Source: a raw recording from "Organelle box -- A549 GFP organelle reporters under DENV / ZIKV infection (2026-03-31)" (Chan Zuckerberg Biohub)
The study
Live A549 human lung adenocarcinoma cells, each well carrying one GFP-tagged organelle marker, are imaged in 3D every 6 h on a spinning-disk confocal, either uninfected (two replicate wells) or given Dengue or Zika virus.

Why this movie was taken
It is one of 9 Zika fields (well D3) with the EEA1 marker, collected alongside 9 Dengue fields (C3) and 17 uninfected fields (A3, B3) for comparison. It was not chosen for what it shows and may be uneventful. Left panel: GFP-tagged EEA1, a marker for early endosomes, as a maximum projection that may not span the full cell depth, shown with gamma 0.7 and fixed contrast; the brightest parts can saturate. Right panel: label-free phase of the same field, one plane, reconstructed from brightfield. Scale 0.352 µm per pixel. Only 4 frames, at 0, 6, 12 and 18 h after the first frame; filming began a few hours after virus was added, exact delay and dose not given. No channel reports which cells are infected. Cells can move, divide or detach unseen between frames. No correction for bleaching, drift or focus was added. Fields of one well may overlap and are not independent replicates.

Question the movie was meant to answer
Do the EEA1-GFP signal, and the shape, number and arrangement of the cells, change over 18 h in a Zika-treated well, and if so how, compared with uninfected wells?

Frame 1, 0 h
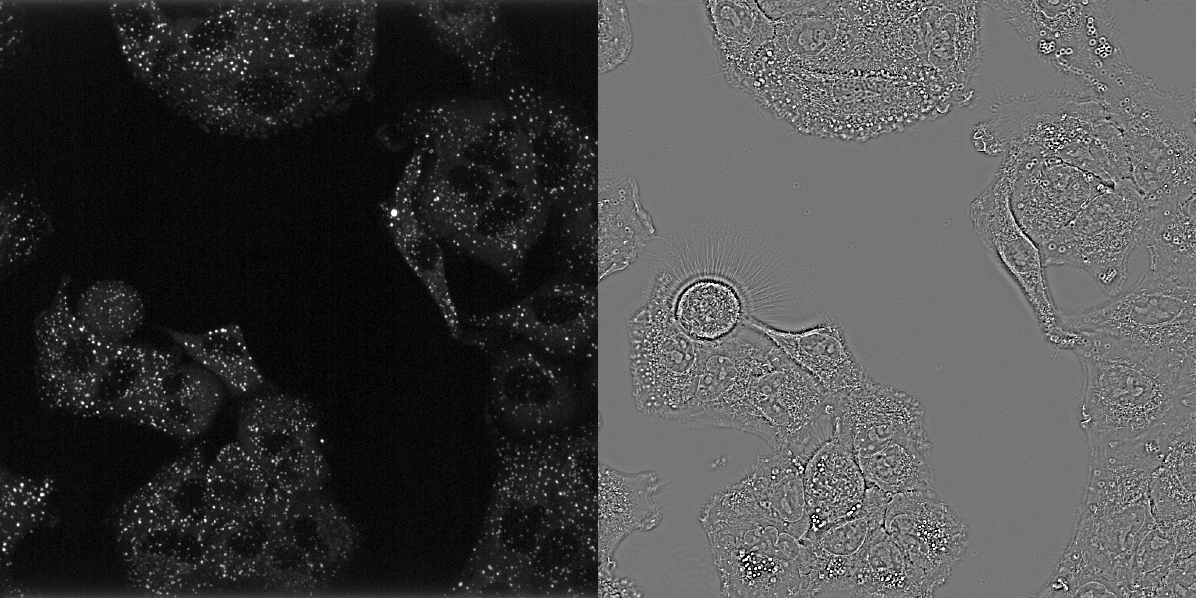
These A549 cells are sorting the material they take up through a scattered population of early endosomes. EEA1 is recruited to these membranes by Rab5-GTP and the lipid PI3P, and tethers incoming vesicles and endosomes so that they can fuse. Cargo then returns to the surface or moves on toward lysosomes. In other work, Zika virus enters by endocytosis and fuses with acidifying endosome membranes, then replicates on remodelled ER. Since virus was added hours ago, much of the first entry wave has probably passed, so the movie mainly tests whether later infection disturbs endosomes or cell survival.

For now the system looks healthy. The cells form flat, cohesive islands separated by bare substrate, and EEA1 marks many discrete puncta throughout the cytoplasm, leaving nuclei dark, with no general collapse into one perinuclear cluster. Puncta size and the diffuse cytosolic EEA1 pool differ between neighbours, which could reflect expression level or cell thickness as much as infection.

One cell on the left island has rounded up, held to the substrate by radiating retraction fibres, with small, dispersed endosomes. Its smooth outline without blebs suggests mitosis, although chromosomes are not labelled and early detachment remains possible. Nothing yet identifies which cells are infected.

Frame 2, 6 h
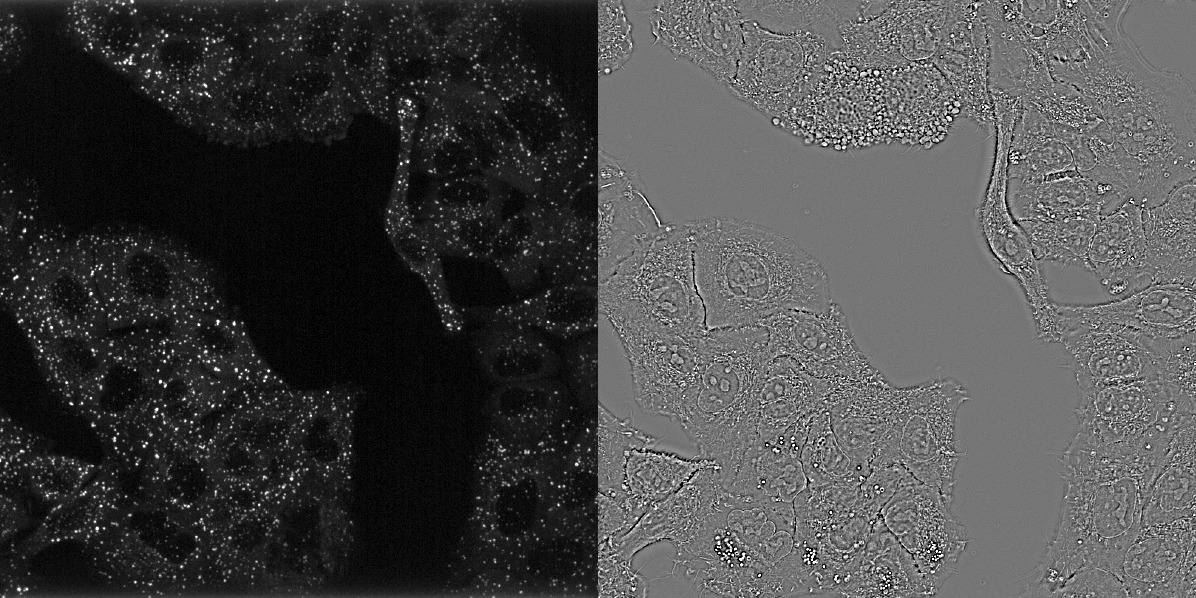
The cells have spread and closed gaps while keeping their early endosomes dispersed, so the uptake and sorting machinery shows no general collapse. Cell cover rises from about 56% to 69% of the field, mostly because loosely joined lobes on the left have become a broad sheet by spreading, migration and some growth. EEA1 puncta per area barely change (about 6.6 to 7.0 per 100 µm²), so the larger endosome total follows cell area.

The rounded cell is gone. Two flat cells with a sharp shared border lie near its former place and its neighbours' nuclei are still there, which favours mitosis and respreading over death. On the opposite bank, one EEA1-dim cell has been replaced by two EEA1-dim cells with small nuclei pressed face to face, very probably new daughters. Both divisions fell between frames. The spindle-shaped cell beside the gap has stretched from about 75 to 90 µm.

The free edge of the upper island, already rimmed with small phase-bright bodies, is now packed with larger ones. Its EEA1 puncta are faint, as they were before. No EEA1 rings outline the bodies, so they are probably not enlarged early endosomes. The outermost bulge past the edge and hold faint diffuse EEA1, so some are probably cytosol-filled blebs; deeper ones could be lipid droplets or vacuoles. Zika can vacuolate other cell types [PMC9555206], but margin cells in an uninfected well carry similar bodies, so they do not mark infection.

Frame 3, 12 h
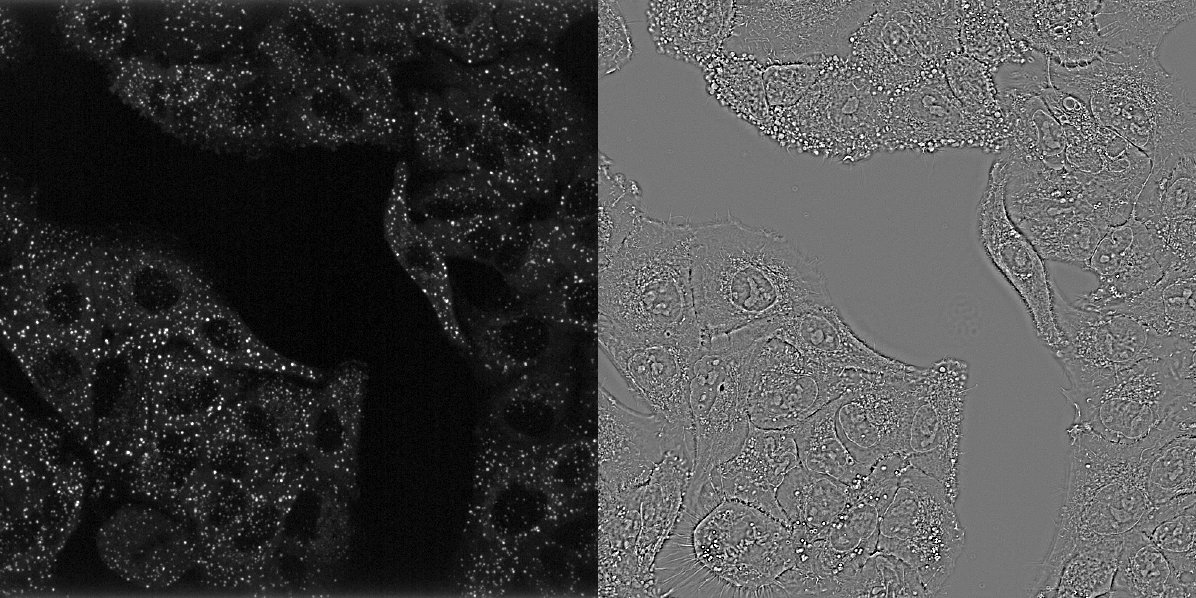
The early endosome network is still dispersed while the islands rearrange, so there is still no sign of general endosomal collapse. In the left island, a cell on the free margin has stretched into a tapered tongue along its neighbours, carrying bright EEA1 puncta into the tip. The spindle-shaped cell has shortened by about 10 µm, withdrawing its upper end, probably through actomyosin contraction after adhesion was lost there.

The cells at the edge of the upper island now look flatter, with nuclei visible again and clearer EEA1 puncta. The phase-bright bodies have not gone, however: they keep to the rims of these cells and now line a longer stretch of margin, including neighbours that had few at 6 h. The state is therefore shifting among edge cells, as blebbing or changing spread would do, rather than simply resolving.

At the lower margin of the left island, a cell has drawn in and is held by retraction fibres; its granule cluster suggests it is the flat cell with the large lobed nucleus seen here at 6 h. That nucleus has been replaced by a textured bar across the cell centre, about 16 µm long and 4 µm thick, which coincides with a narrow strip that excludes EEA1. This is very probably a metaphase plate, so the cell is in mitosis rather than detaching. Its endosomes are about as dense as at 6 h but lack bright members, which suggests less endosome fusion or less EEA1 on each membrane.

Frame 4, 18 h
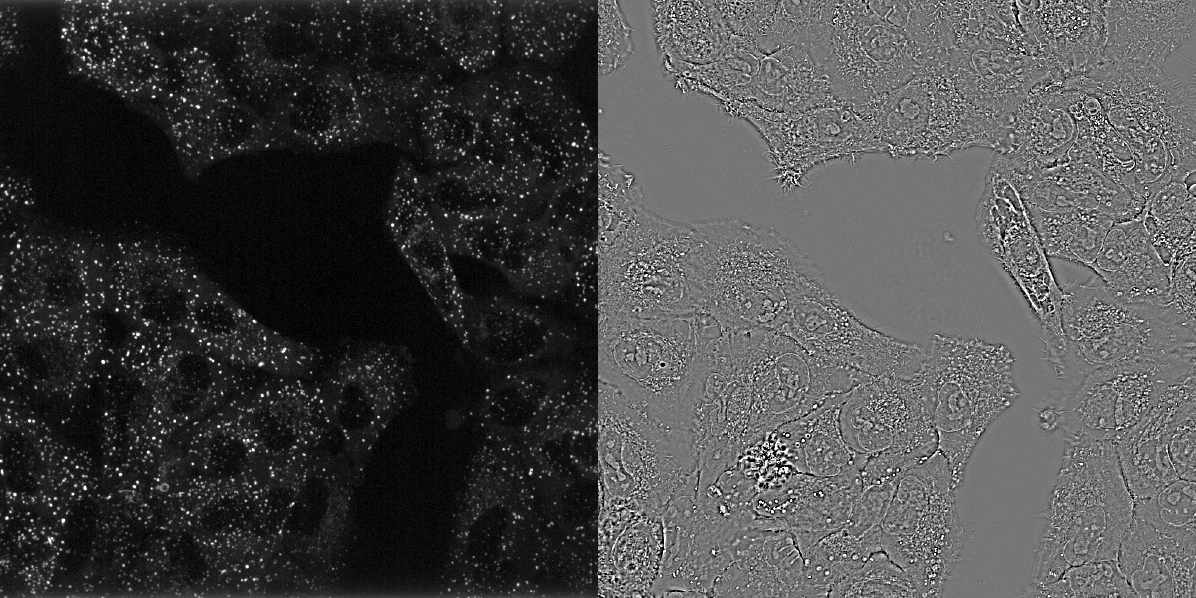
The early endosome network stays intact at the last time point: most cells, including those on free margins, still hold dispersed EEA1 puncta around dark nuclei. The cell at the left island's outer corner has spread a broad, puncta-bearing front into the gap, and the tapered tongue has widened. The upper island's edge has now lost most of its phase-bright bodies and pulled into a pointed corner, so the bodies were a passing state of edge cells that kept their endosomes and stayed attached.

The contracted cell is no longer visible and flat cells occupy its place. Since it held a probable metaphase plate at 12 h, division and respreading are the likeliest outcome, although its daughters cannot be traced. A coarse, strongly refractile clump about 20 µm wide has appeared nearby, roughly where a small granular cell lay at 12 h rather than in the dividing cell's place. It may be that cell made compact, a heavily vacuolated cell, or remains of a dead one. EEA1 puncta appear at ordinary density over it, but in the projection they could belong to cells above or below. An EEA1 ring about 2–3 µm wide beside it could be a macropinosome or a phagosome taking up debris.

The spindle cell is now coarse inside, perhaps from stress or thickening, yet keeps its puncta. Without an infection marker, these isolated changes cannot be assigned to Zika.

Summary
EEA1 tethers incoming vesicles and early endosomes for fusion, allowing A549 cells to sort internalised cargo toward recycling or lysosomes. This network stayed dispersed around dark nuclei throughout 0–18 h, without general loss or perinuclear collapse.

The cells were much more dynamic. Between 0 and 6 h, loosely joined lobes on the left became a broad sheet. A cell rounded at 0 h was replaced by two flat neighbours at 6 h, and on the opposite bank one cell gave way to a pair with nuclei face to face; both fit division. A third cell held a probable metaphase plate at 12 h and was replaced by flat cells at 18 h. Edge cells of the upper island carried phase-bright bodies from 0 h, were packed with larger ones at 6 h, had them along more of the margin at 12 h, and lost most by 18 h. The left island extended a tapered tongue at 12 h and a broad front at 18 h. The spindle cell stretched, shortened, then became coarse inside. A refractile clump appeared at 18 h.

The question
Largely answered for this field, with no visible Zika effect. Cell cover rose from about 56% to 76%; in four uninfected fields from two wells it rose from 49–58% to 68–82%. EEA1 puncta per 100 µm² went from 6.6 to 7.2, against 6.3–6.8 to 6.8–7.2 uninfected, and puncta brightness changed by less than 10% in each. Rounded cells, edge bodies and coarse cells also occur in uninfected wells. Cell number probably rose through division, but cells crossing the field edges prevent a reliable count. No widespread rounding or detachment appeared by 18 h. An early effect on entry would be missed: in Vero cells, Zika meets EEA1 endosomes within 2–10 minutes and fuses in late endosomes [PMC6500006]. With few fields, projected images and infected cells unmarked, a small or infected-cell-specific effect remains possible.

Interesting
1. Edge cells gained and then lost phase-bright bodies not ringed by EEA1. The outermost bulge from the edge and hold diffuse EEA1, suggesting blebs; deeper ones could be lipid or lysosomal. Similar bodies in an uninfected margin argue against a Zika-specific cause. The loss is secure, the identity is not. Test with membrane, LAMP1 and lipid dyes, plus faster imaging.

2. The cell with the metaphase plate kept its endosome density, but its brightest puncta fell to under half their 6 h brightness with no rise in diffuse EEA1. Rounded cells at 0 h here and in an uninfected well also lacked bright puncta. Mitosis may reduce endosome fusion or EEA1 loading; focus and thickness could contribute. Confidence is moderate for the pattern, low for the cause. Test with labelled chromosomes and volumetric EEA1 measurements.

3. The 18 h clump lies beside an EEA1 ring, so neighbours may be engulfing debris. However, granule-rich cells were present in this island from 0 h, and the clump may be one that became compact. Confidence is low. Test with death and membrane dyes, PI3P and LAMP1 reporters, and minute-scale 3D imaging.

